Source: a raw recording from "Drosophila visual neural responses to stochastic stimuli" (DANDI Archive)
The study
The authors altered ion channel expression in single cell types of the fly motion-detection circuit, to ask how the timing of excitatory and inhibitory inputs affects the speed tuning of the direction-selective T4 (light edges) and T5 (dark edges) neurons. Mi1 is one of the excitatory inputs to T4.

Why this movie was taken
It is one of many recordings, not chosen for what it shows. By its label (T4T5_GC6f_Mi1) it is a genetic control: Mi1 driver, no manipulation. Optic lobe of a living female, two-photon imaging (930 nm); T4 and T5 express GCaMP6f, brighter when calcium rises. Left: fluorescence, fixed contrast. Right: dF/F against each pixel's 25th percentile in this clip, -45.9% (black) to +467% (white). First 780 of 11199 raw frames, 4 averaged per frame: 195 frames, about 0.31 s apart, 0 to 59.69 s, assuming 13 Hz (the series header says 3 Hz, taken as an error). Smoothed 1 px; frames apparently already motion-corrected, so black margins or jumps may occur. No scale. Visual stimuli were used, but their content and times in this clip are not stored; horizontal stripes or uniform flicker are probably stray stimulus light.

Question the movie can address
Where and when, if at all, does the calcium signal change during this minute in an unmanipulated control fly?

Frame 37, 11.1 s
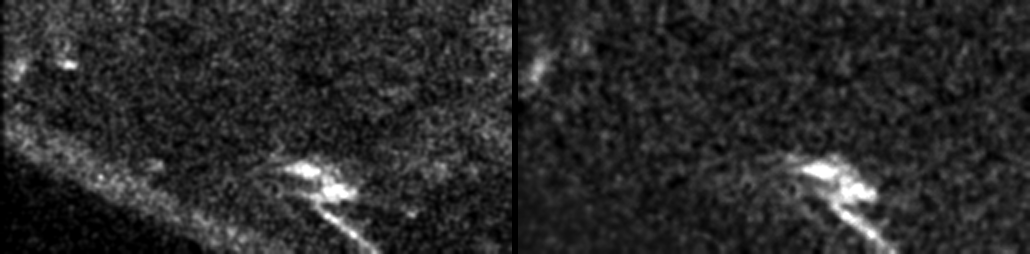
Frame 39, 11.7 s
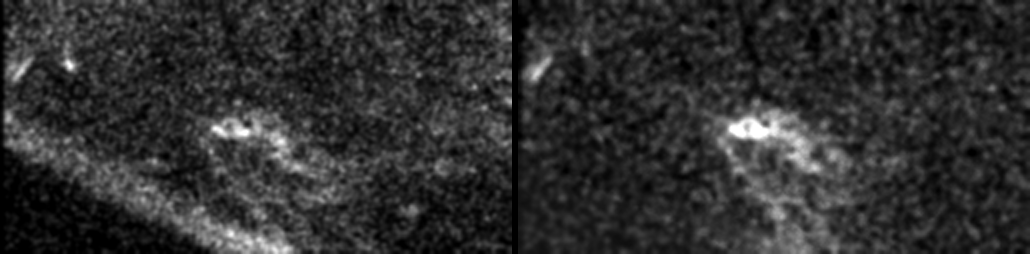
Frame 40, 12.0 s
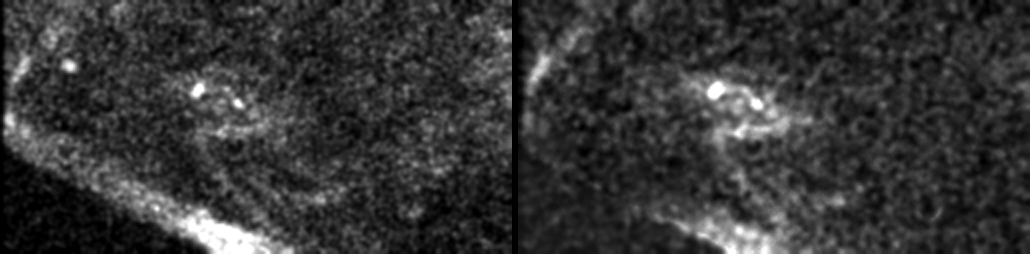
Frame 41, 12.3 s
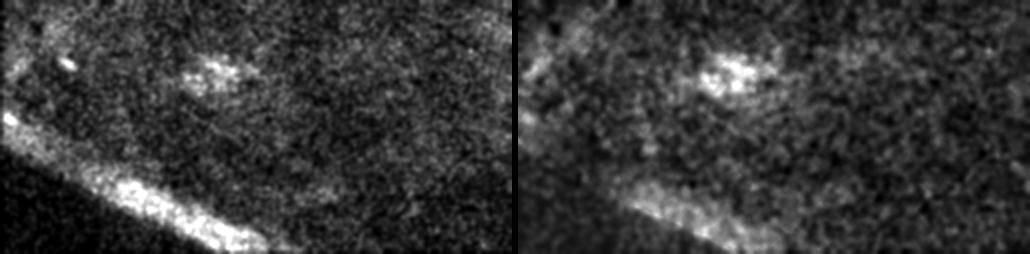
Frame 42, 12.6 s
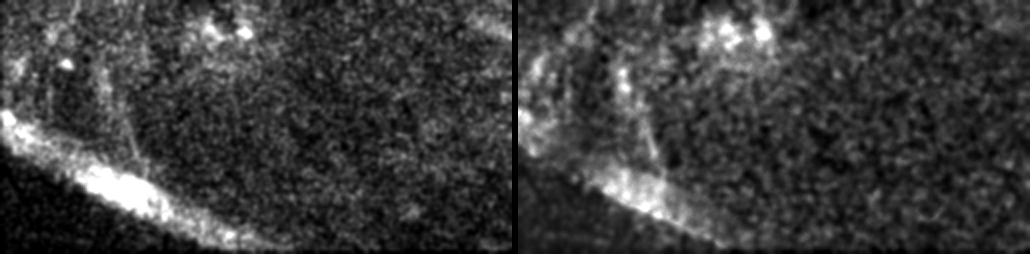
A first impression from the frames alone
Responses follow a hidden 2 x 2 schedule: two sweep directions, each with the band active and then silent, repeating after about 48 s. Seen: sweeps start about 12 s apart. Their order is direction A with band (10.8-13.2 s), A with little band (22.8-25.5 s), reverse direction B with band (32.6-36.0 s), B with little band beside the track (45.5-48.3 s), then A again from 56.6 s. Four steps of about 12 s give the 48 s repeat. At 59.1 and 59.7 s the axon-like strand, the arc and the neurite beyond the band's far end reappear at nearly the same sites as at 11.1-11.7 s. Known: T4 and T5 share lobula plate layers, but T4 dendrites lie in the medulla and T5 dendrites in the lobula. Inference: the stimulus set is probably two directions by two edge polarities, and the band is the dendritic layer of only one of T4 or T5. The strong return at 59 s argues against bleaching or rundown as the cause of the weak second sweep. Only one full cycle is present.

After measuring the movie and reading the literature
Fly motion cells reveal a hidden edge schedule
Leaked screen light and travelling calcium waves together suggest that the fly was shown light and dark edges moving in two opposite directions, one about every 12 seconds, and that a bright band, three quarters of which (21 of 28 segments) answered mainly light edges, is probably the input layer of the light-edge cells.

The limits come first. No stimulus log, cell-type label or image depth is available, the source paper could not be opened, and the clip holds one cycle and about a quarter of the next. The edge identities and anatomical names below are therefore inferences.

T4 cells signal moving light edges and T5 cells moving dark edges. Their dendrites lie in different neuropils, but their terminals share direction-specific layers of the lobula plate. The first reader proposed, from the responses alone, two directions by two polarities.

The order of events is as stated. Activity travels up the terminal column at 10.8-13.5 s and 22.8-25.8 s, and down it at 32.9-36.0 s and 45.2-47.1 s. The same order, with reversal between steps 1 and 3, is found in 5 of 6 movies; other3 shows no reversal. At 59.1-59.7 s the pattern matches that 48 s earlier (r 0.62-0.70), far above spatially shifted controls (at most 0.06). That is one partial return, and no other movie shows it.

Stray screen light gives an independent clue. Outside the tissue the background climbs from 17 to 31 in step 1, falls in step 2, climbs in step 3 and falls in step 4. This occurs in 5 of 6 movies; in other4, the CT1-toxin fly, the step 3 rise is missing. I infer that steps 1 and 3 are light edges and steps 2 and 4 dark edges.

This suggests a name for the band. It rises 144% and 132% in the light steps, but 12% and 33% in the dark steps, whichever background is subtracted. That fits T4 dendrites in medulla layer 10. However, only 21 of 28 segments show at least a twofold light preference. The other seven, at the left, also answer dark edge B, and one answers it more than light edge B. The left end has further events near 9.4, 37.5 and 57.5 s that I cannot assign. The band is in one movie only.

Terminals active in direction A lie about 40-58 display pixels beside those active in B over the upper 120 rows, although the offset vanishes or reverses below. Two other movies show a similar offset and three do not by this measure. Light responses exceed dark ones in 5 of 6 movies; other4 is the exception.

The biology is established. The nearest paper opened, PMC8769539, uses bright and dark edges to sort T4 and T5 terminals. What remains new is only the decoding of an unlabelled stimulus.

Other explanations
1. Rundown or bleaching causes the weak second sweep (under 3%). Against: band returns to +132% in step 3 and the pattern returns at 59 s.
2. Same polarity, different contrast or speed in steps 2 and 4 (about 7%). Against: opposite sign of the light change in 5 of 6 movies. Extra parameters besides polarity are not excluded.
3. Band is T5 dendrites (about 5%). Against: it answers brightening. For: the dark-edge response in 7 of 28 segments.
4. Band is mixed neurites, a cell-body layer, or T4 dendrites with another structure overlapping at the left end (mixed or rind about 15%). Against rind: ordered sweep and selectivity stronger than terminals. Not tested: depth.
5. Background plateau is calcium haze, not screen light (about 5%). Against: lasts about 8 s after the calcium events, lies outside tissue, same timing in 5 of 6 flies.
6. Background subtraction creates the band's preference (under 2%). Against: same ranking with none or any of 3 backgrounds.
7. Motion or focus (under 3%). Against: local waves that reverse.
8. Wrong clock: at 3 Hz all times stretch 4.3-fold; the order stays.

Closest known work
Nearest, opened: PMC8769539 (passages read). GCaMP6f in T4/T5 terminals; full-contrast dark and bright edges in four or eight directions at 20 deg/s, used to identify T4 and T5 terminals by contrast and direction; layers A and B prefer front-to-back and back-to-front. Same: edge logic and layer separation. Differs: terminals only in the passages read, pseudo-random order, known stimulus.
PMC5582866 (passages read): T4 dendrites in the most proximal medulla layer, T5 in the innermost lobula layer; T4 answers increments, T5 decrements; both project to direction-specific lobula plate layers. Cites Maisak et al. 2013, not opened.
PMC5047565 (abstract opening only): topographic map of terminals in the lobula plate. Differs: diagonal motion.
Left as new: only the decoding of this file's unlabelled stimulus; no new biology.

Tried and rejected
Rundown, bleaching, motion, calcium haze and background subtraction as causes. The 48 s return of activity in other movies: not found, weak test. The band in other fields: none contains it. Reading the source paper: not available. The first script failed on an import.
Could processing produce it? Averaging 4 frames blurs order below 0.3 s but cannot reverse waves lasting about 3 s. The dF/F panel was used only for the first overview; measurements are from the fluorescence panel, converted back from 8-bit display, so bright peaks (saturated) and dark background (clipped) are underestimated. The excerpt, 780 of 11199 frames, is why the repeat cannot be established. A single plane could superimpose structures at the left end of the band.

